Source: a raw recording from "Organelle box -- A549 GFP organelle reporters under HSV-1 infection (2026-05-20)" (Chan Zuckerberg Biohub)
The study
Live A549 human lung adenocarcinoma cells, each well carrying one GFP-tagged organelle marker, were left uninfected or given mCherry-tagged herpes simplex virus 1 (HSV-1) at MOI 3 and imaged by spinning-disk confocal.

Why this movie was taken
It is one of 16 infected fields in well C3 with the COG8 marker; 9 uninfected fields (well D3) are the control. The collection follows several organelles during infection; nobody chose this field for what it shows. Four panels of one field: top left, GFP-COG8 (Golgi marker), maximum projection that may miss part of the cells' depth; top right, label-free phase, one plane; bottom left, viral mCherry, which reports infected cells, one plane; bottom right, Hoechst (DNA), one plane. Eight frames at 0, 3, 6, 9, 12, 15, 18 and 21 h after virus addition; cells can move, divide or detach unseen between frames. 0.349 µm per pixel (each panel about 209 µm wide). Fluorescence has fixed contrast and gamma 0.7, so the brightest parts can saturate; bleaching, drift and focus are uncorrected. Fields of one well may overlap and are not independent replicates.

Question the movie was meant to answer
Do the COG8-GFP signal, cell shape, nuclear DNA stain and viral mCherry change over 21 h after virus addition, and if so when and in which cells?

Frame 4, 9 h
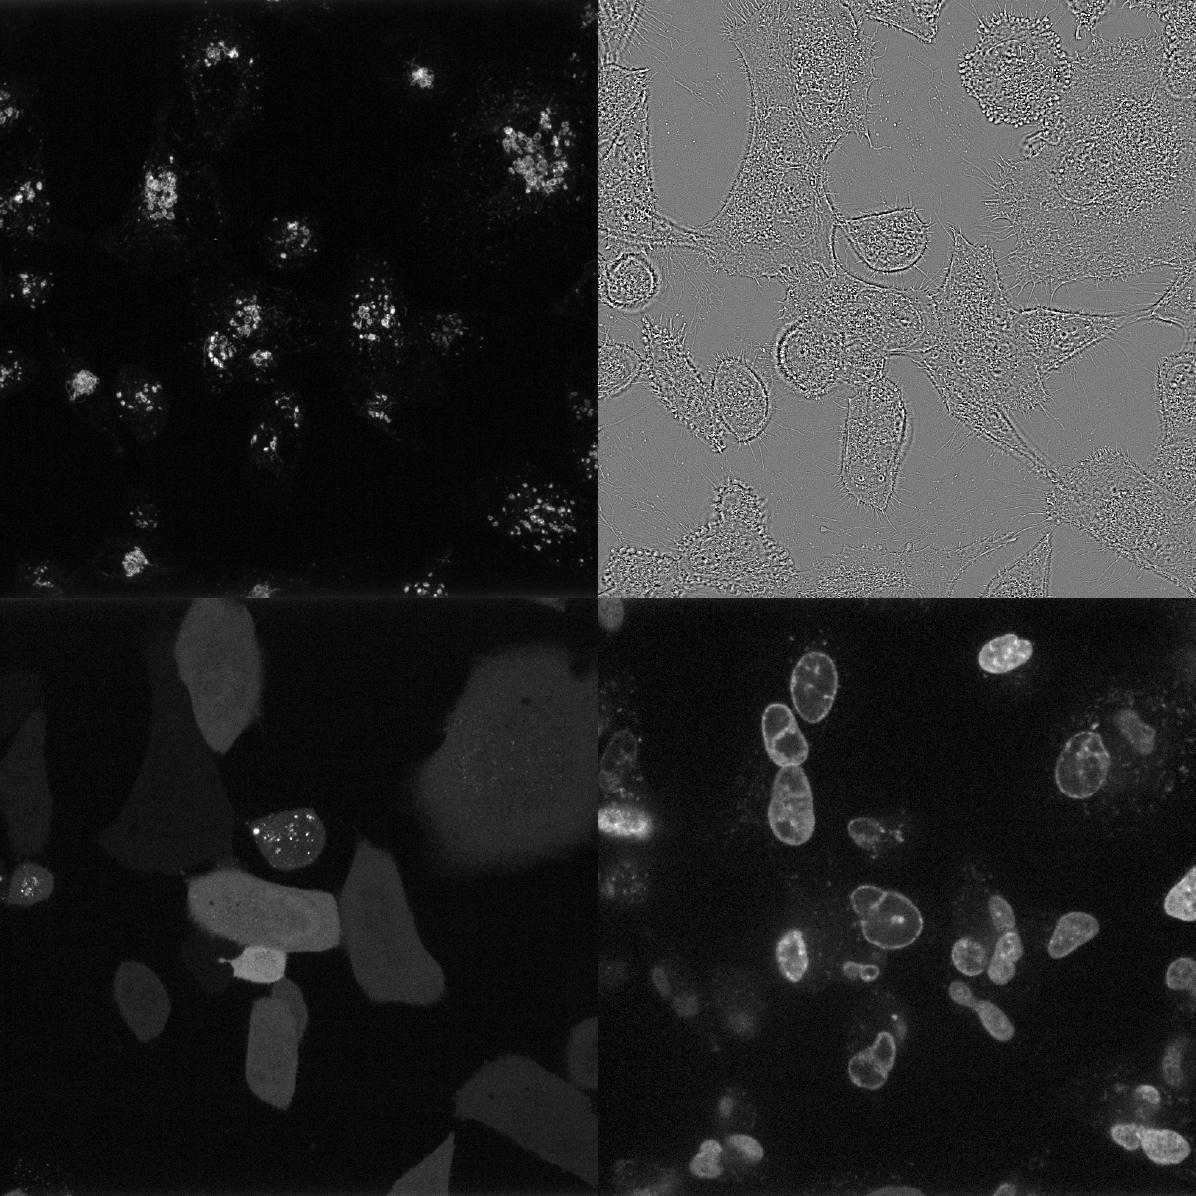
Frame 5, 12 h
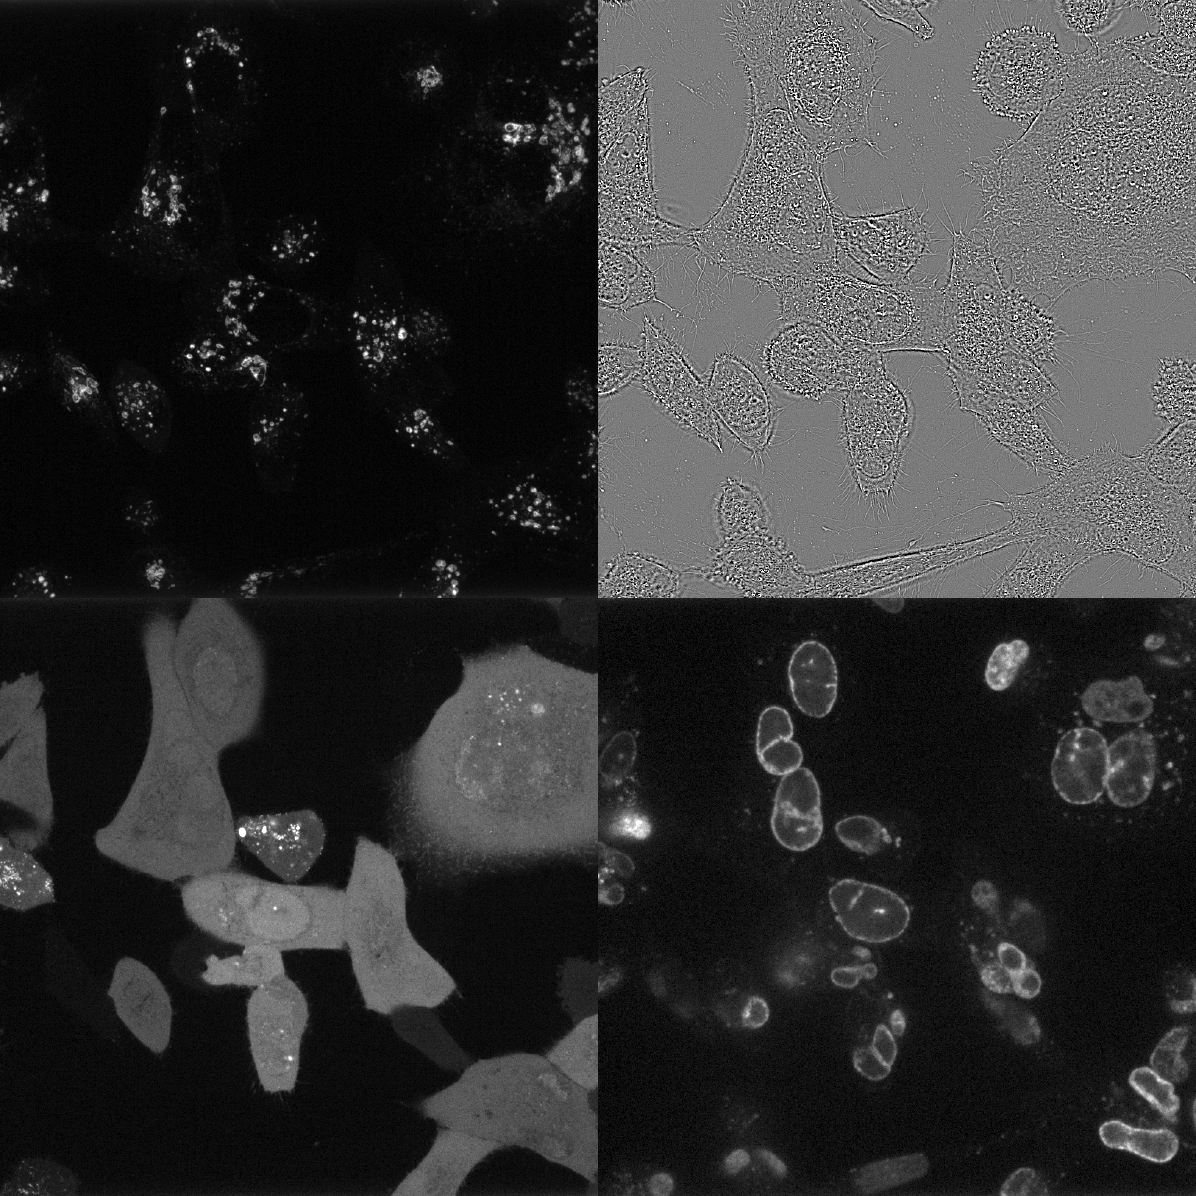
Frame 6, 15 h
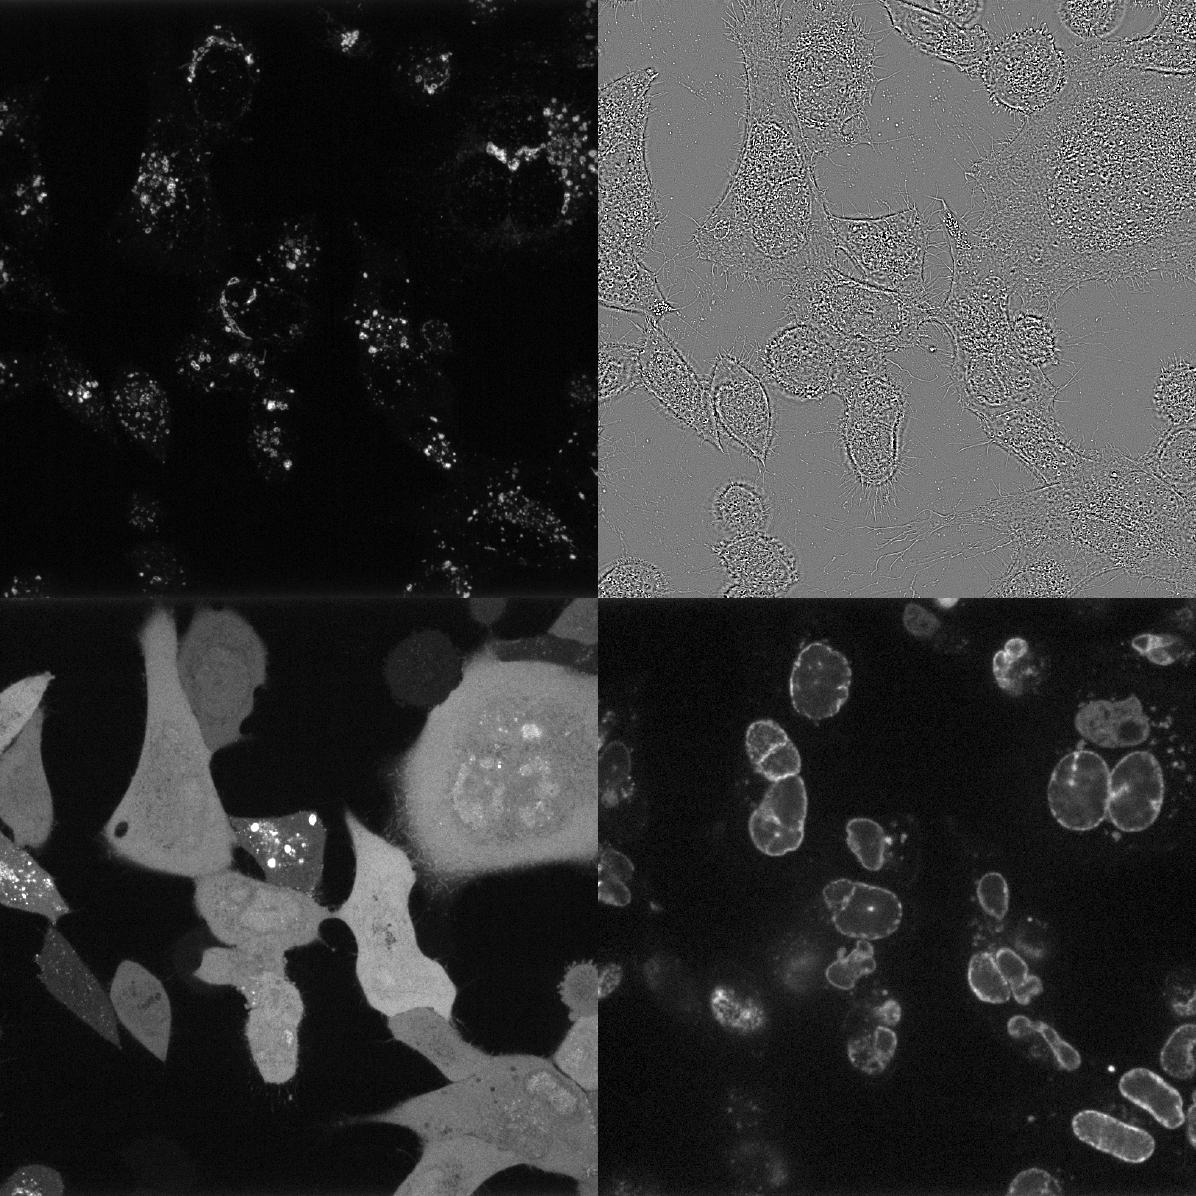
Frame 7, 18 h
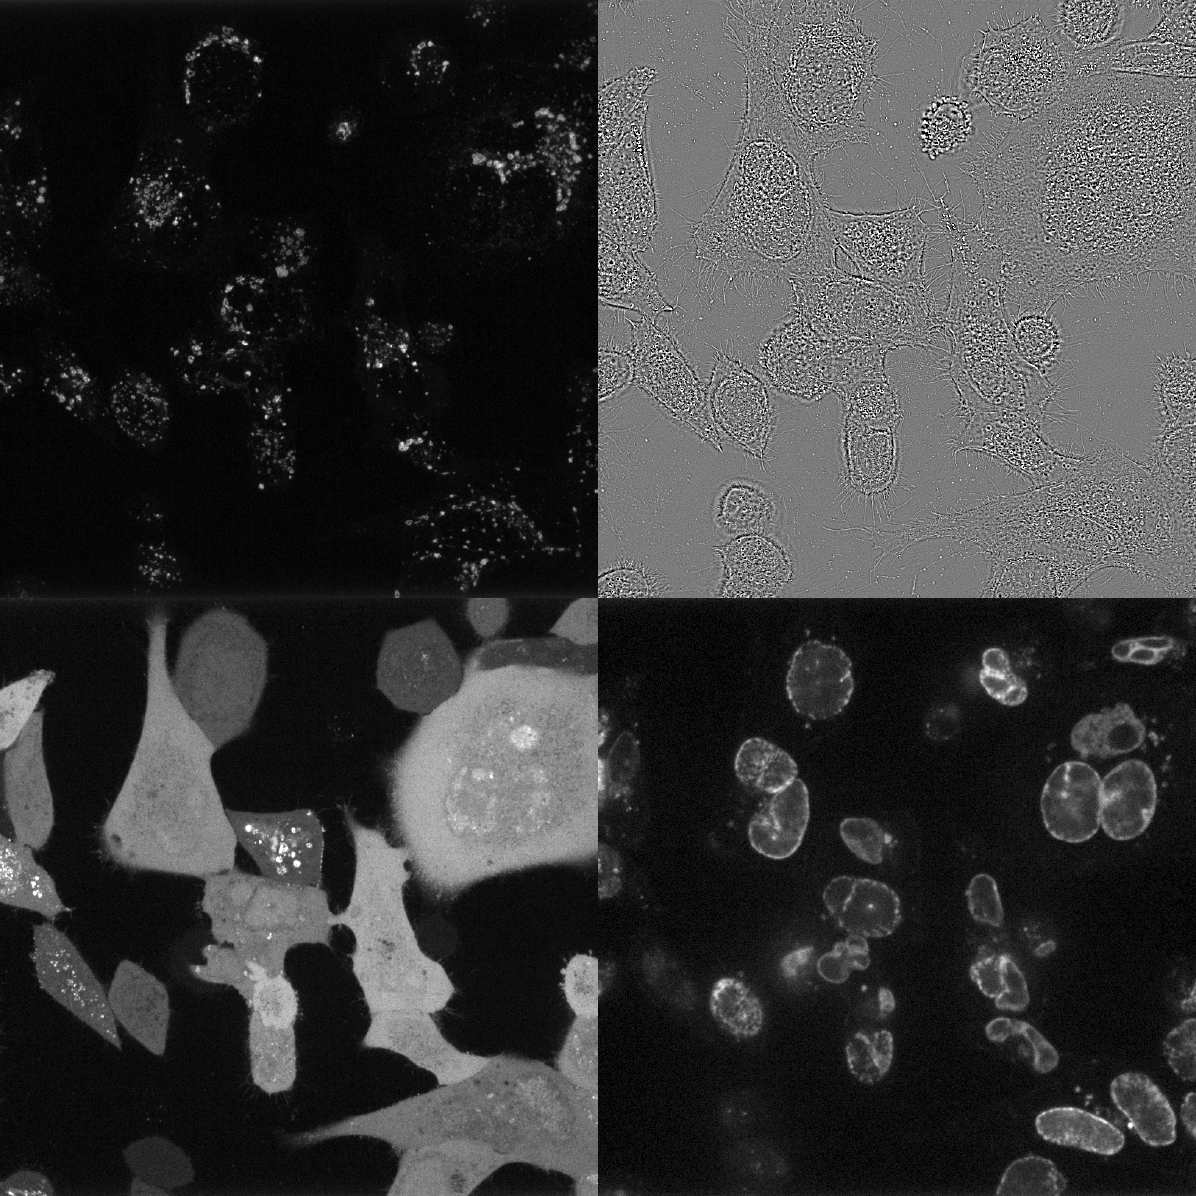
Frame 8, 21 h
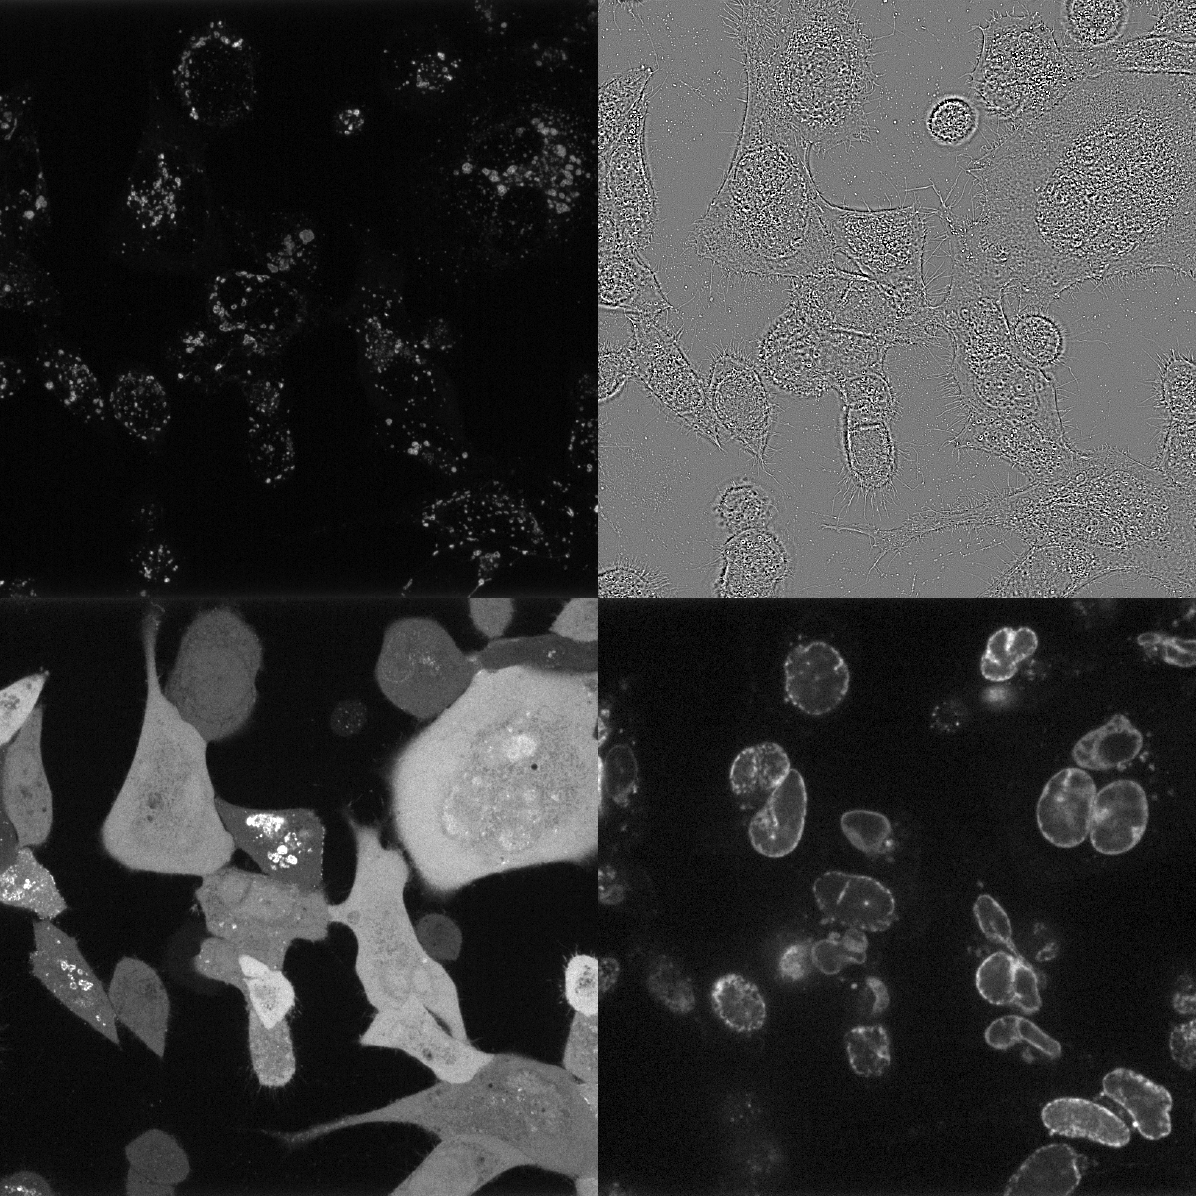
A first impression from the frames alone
One cell concentrates mCherry in bright bodies from first clear detection while its diffuse signal stays low. Seen: when first clearly positive at 9 h this cell already holds many intense bodies over a dim diffuse background. Its diffuse level stays visibly below that of the surrounding cells through 21 h, while the bodies persist and gather into two dense clusters. Neighbours show mostly diffuse mCherry. Known: mCherry resists acid and protease and can accumulate in lysosomes. Inference: this may be a different infection state, such as a restricted infection with autophagic or lysosomal clearance of viral protein, uptake of mCherry-rich debris from another cell, or viral protein aggregation, instead of simply a later stage.

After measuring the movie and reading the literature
Bright viral spots lie partly inside the nucleus
In one infected cell flagged as odd, one of two clusters of bright viral signal appears to lie inside the nucleus and the other beside it, which argues against digestion in lysosomes for the nuclear cluster; what the spots are was not tested, and only one other cell of the eleven body-rich cells or patches reviewed shows enclosed nuclear spots as clearly.

What cannot be tested here comes first. The tagged viral gene is not named, there is no lysosome or late-protein stain in this well, and mCherry and Hoechst are single slices not stated to share a plane. The cause of the bright bodies is therefore inference.

The bodies are real. The flagged cell shows them in all five frames from 9 to 21 h, growing from 179 to 1018 px, and the same detector finds none in two of two uninfected fields. The rest of the description needs correcting. The cell was already faintly and evenly positive at 6 h. Its diffuse signal then rose from 0.007 to 0.214; at 9 h it exceeded three of five measured non-punctate neighbours, and later it matched one neighbour with few bodies while two others reached about twice its level. A second body-rich cell in the field rose to 0.42. Bodies and low diffuse signal are thus separable, and an apparent inverse relation across objects reversed sign under an absolute threshold, so I dropped it.

The useful result is location. At 21 h one cluster lies within the nuclear outline and the other just outside it. Body area in the nucleus is 0.66-0.78 from 12 h, but a placement control reaches nominal p<0.05 in only two of five frames (15 and 21 h), and at 9 h there is no enrichment. A C3_5 cell shows enclosed nuclear bodies more plainly. Automatic counts favour the nucleus in 21 of 23 objects at 21 h, but review removed four false ones, all in C3_10. Of about 11 remaining cells or patches only two are clearly nuclear, about two probable, two mainly cytoplasmic and five ambiguous. The claim is limited to those two cells.

Lysosomes and engulfed debris do not readily explain a nuclear cluster, and the cell's Golgi dispersal resembles that of its infected neighbours. I favour viral protein collecting in nuclear and juxtanuclear bodies (about 55%), without choosing between assembly sites and aggregates; aggregation was one of the first reader's own options. The cytoplasmic cluster stays open: overlap with COG8 passes controls only at 21 h, extranuclear Hoechst spots show a non-significant overlap at 21 h, and another cell has hollow ring-like bodies.

Tagged VP26 is already known to form nuclear aggregates in some cells (PMC3432071), and viral particles occupy nuclear and juxtanuclear sites. Left as new is only a live A549 example. mCherry was not projected, so projection did not create the bodies; optical thickness could affect their apparent depth, and three-hour sampling hides their formation.

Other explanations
(1) Lysosomal, endosomal or autophagic accumulation as the cause of most of the target's bodies: about 0.15; for its cytoplasmic cluster alone it is open, about 0.35. Against: the nuclear cluster. For: hollow ring-like bodies in another cell (a check #2/#3, one cell), and at 21 h bodies cover 0.42 of extranuclear Hoechst-positive spots against 0.09 for shifted controls (95th percentile 0.43, so not significant; no excess at 9-15 h; 18 h has 4 px and is uninformative). No LAMP1 or LC3.
(2) Uptake of mCherry-rich debris: about 0.07. Against: nuclear cluster and the cell's own diffuse rise. One bright small cell is nearby at 3-6 h, so it is not excluded for cytoplasmic bodies.
(3) Aggregation caused by the tag, versus working assembly sites: not separable; both lie inside the best explanation. The first reader's aggregation option therefore stays open.
(4) Later stage only: about 0.15. The target and the elongated neighbour were both positive at 6 h (0.007 and 0.010), yet only the target had many bodies at 9 h. That is one comparison at 3 h spacing.
(5) Imaging: about 0.08 for a false nuclear location. mCherry and Hoechst are single slices; the record does not say they share a z plane, and optical thickness can place a body above or below a nucleus on it. Saturation and gamma enlarge bodies but do not move them.

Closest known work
Nearest: PMC3432071 (opened, passages): fluorescently tagged HSV-1 VP26 forms nuclear aggregates depending on tag, cell type and stage (25% of nuclei at 6 h and 70% by 10 h with one GFP construct; first few at 12 h with untagged virus); many lack capsids. Same: nuclear bodies in a subset of cells. Differs: known tag, timed counts in separate samples, different cells, no whole-cell diffuse marker. Left as new: only a live A549 example with a Golgi marker and an undeclared tag.
PMC7948757 (opened, passages): large cell-to-cell variation in stage at MOI 3; Golgi fragmentation accompanies cytoplasmic capsids. Differs: known ICP0/gC and VP26/gM labels, HFF cells.
PMC12716837 (opened, passages): VP26 in the nucleus and in juxtanuclear assembly compartments, U2OS, frozen cells.
PMC9327678 (not opened, abstract): vhs-GFP in juxtanuclear clusters.
PMC11311385 (not opened, listing): HSV-1 xenophagy, relevant to the lysosomal rival.

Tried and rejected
Inverse relation between bodies and diffuse level: the first detector gave rho -0.34 at 21 h (n=162), but its threshold scaled with diffuse level. With an absolute threshold the sign reverses at every time: rho +0.26, +0.39, +0.44, +0.35, +0.30 at 9-21 h, n=96-162. The absolute detector is biased the other way, so neither sign is trusted and the claim is dropped.
First segmentation returned nothing. The replacement splits and merges cells, so counts in a check are objects, not cells. Hand ROI for 'right elongated' at 21 h (0.172) seems misplaced and is unused. C3_10 crop in a check was off target.
COG8 overlap of cytoplasmic bodies: above shifted controls only at 21 h (0.50 against 95th percentile 0.48); within controls at 9-18 h, and COG8 is a projection.
Rim/interior Hoechst ratio of the target was 1.00-1.26 and did not confirm margination; this remains a visual impression.

